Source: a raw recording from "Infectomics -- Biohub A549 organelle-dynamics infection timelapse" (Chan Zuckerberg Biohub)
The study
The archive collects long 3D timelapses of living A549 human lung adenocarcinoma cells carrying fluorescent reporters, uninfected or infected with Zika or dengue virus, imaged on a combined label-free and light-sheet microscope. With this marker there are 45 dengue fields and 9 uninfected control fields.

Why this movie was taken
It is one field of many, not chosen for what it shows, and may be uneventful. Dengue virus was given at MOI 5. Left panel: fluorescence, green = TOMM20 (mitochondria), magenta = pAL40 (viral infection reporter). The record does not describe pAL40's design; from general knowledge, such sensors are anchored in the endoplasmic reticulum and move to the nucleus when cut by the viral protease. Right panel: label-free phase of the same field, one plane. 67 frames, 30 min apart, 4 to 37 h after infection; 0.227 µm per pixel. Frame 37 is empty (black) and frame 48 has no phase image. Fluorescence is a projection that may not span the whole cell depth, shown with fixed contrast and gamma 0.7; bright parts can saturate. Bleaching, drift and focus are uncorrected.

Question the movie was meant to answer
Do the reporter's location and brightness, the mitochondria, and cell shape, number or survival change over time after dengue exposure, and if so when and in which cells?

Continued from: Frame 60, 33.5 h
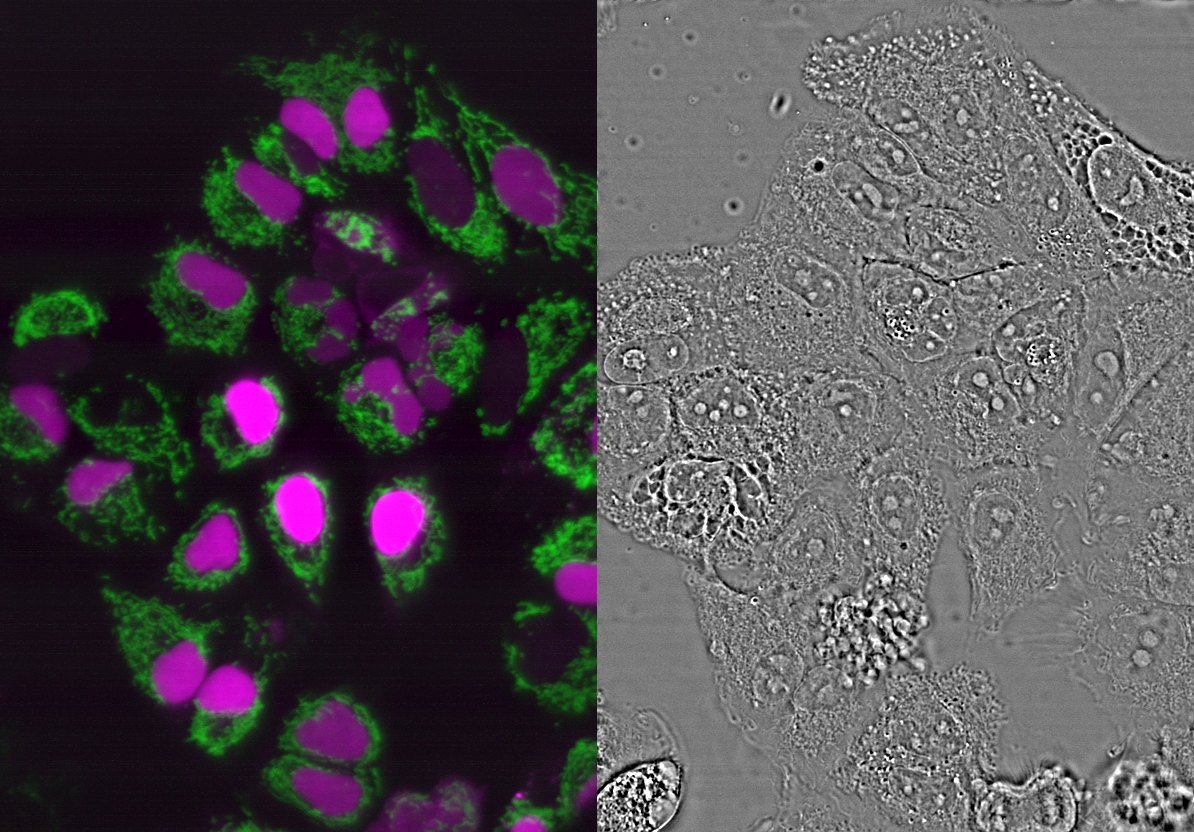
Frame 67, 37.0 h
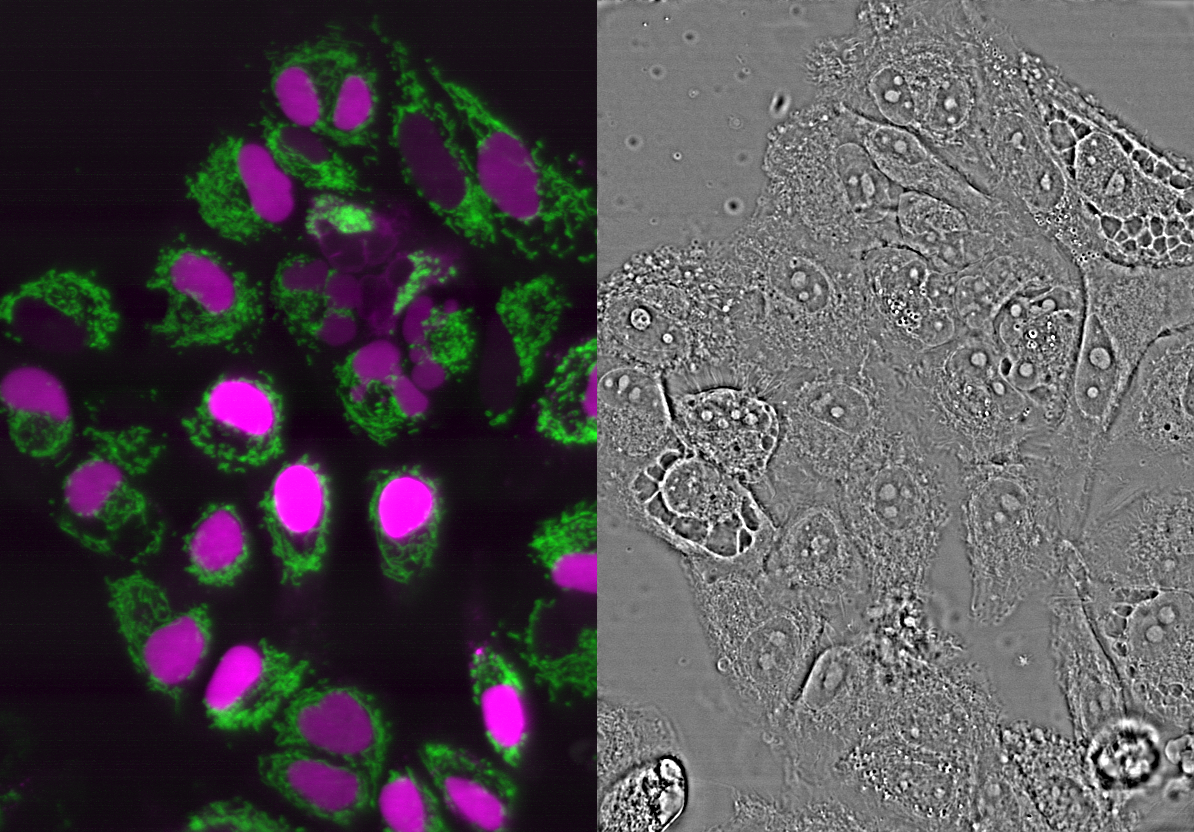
The lower-edge cell was dividing, not dying: by 34.0 h the pAL40-flooded, blebbing cell I left open at 33.5 h has become two daughters with refilled nuclei, which later spread. Another cell with a strongly filled nucleus crawls in beside the rounded refractile cell, trailing a long process, so strong reporter conversion still permits migration.

Vacuolation continues as a slower, separate course. In the moderately bright left-hand cell and the elongated upper-right cell, small vacuoles give way to fewer, larger chambers, probably by swelling and fusion, yet both keep nuclear pAL40 and TOMM20 threads. A neighbour at the left margin vacuolates at about 34.5 h and clears by 36.5 h, and the lower-right weak expresser develops vacuoles by 37.0 h. The weak left-hand cell that recovered stays spread, but its weak sister retracts abruptly by 37.0 h with retraction fibres and nucleoli still visible; stress or early mitosis could explain this.

The honeycomb cell's remains break up by 37.0 h. The rim-only cell's daughters still hold pAL40 outside their nuclei, supporting little cleavage, whereas one right-edge nucleus is still slowly gaining it. The brightest responders stay unvacuolated with networked mitochondria, so conversion alone does not predict damage by 37 h.

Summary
Dengue translates its polyprotein at the ER, and its protease would free pAL40, if built like similar sensors, to enter nuclei. Most cells hold pAL40 outside dim nuclei at 4 h. Nuclear signal rises in a few cells from about 7 to 8 h and in many by 10 to 18 h, as cytoplasmic signal falls. This fits cleavage and import, and matches a published dengue sensor that starts moving at about 8 h and reaches half its maximum at about 14 h [PMC9640912]. Timing and expression are uneven; weak expressers remain uninformative.

The cells keep cycling. The two strongest responders divide at about 17.5 to 19 h, the compact cell first and the spindle-shaped cell about an hour later: pAL40 floods the cytoplasm, then refills the daughters' nuclei within about an hour, as expected of soluble sensor after envelope reassembly. The rim-only cell divides by 32 h, yet its daughters keep pAL40 largely cytoplasmic, as expected if little was cut.

Damage comes later and selectively. Granules and vacuoles become conspicuous from 26 to 27 h and spread by 28 to 37 h. One vacuolated cell collapses and loses its signal at 33 h, while others recover. TOMM20 networks stay threadlike in most survivors.

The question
The movie answers this largely for the reporter. Across the field, pAL40 and TOMM20 overlap positively at 4 h (correlation 0.35) and become opposed by 16 h (−0.5). A dengue field in another well does the same, while three uninfected fields start at 0.24 to 0.33, stay near or above zero or slip to −0.1, and keep dark nuclei, so infection is the likely cause of the shift. Nuclear signal then diverges: three of the four brightest daughters stay saturated to 37 h, the fourth falls by about half from 24 h, the central lobed nuclei and an early responder at upper right fade, and one right-edge nucleus still rises. Saturation, bleaching and depth limit these readings. Mitochondria reshape with spreading and division but show no general fragmentation; TOMM20 dims by roughly two fifths to a half here and in two uninfected fields measured, so that loss is probably bleaching rather than infection. Divisions and incoming cells raise cell number through 34 h; there is one clear death at 33 h and probable deaths at the lower edge. Honeycomb vacuoles were not seen at the times sampled in the uninfected fields, but with so few fields and no viral stain, the damage is only probably due to dengue.

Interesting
1. Vacuolation does not track reporter strength: weak and moderate cells swell, while the brightest central responders do not by 37 h, and several swollen cells recover. ER or endolysosomal stress may depend on something other than protease activity. The mismatch is fairly certain here; the cause is not. ER and LAMP1 markers with viral RNA staining would test it.

2. Mitosis may reveal sensor state. Strong responders refill daughter nuclei rapidly, but the rim-only cell's daughters do not for about 5 h. This probably separates cut from uncut sensor, though only one cell here shows the second pattern. A protease inhibitor or cleavage-resistant sensor, with NS3 staining, would test it.

3. The central cell with a lobed nucleus passes lobing to both daughters, whose lobes deform for about 28 h. An inherited lamina or chromosome-segregation defect seems likelier than infection, since lobes exist at 4 h and an uninfected field also holds a cell with several nuclear compartments; confidence is moderate. Lamin and DNA labels with lineage tracking in uninfected cells would test it.

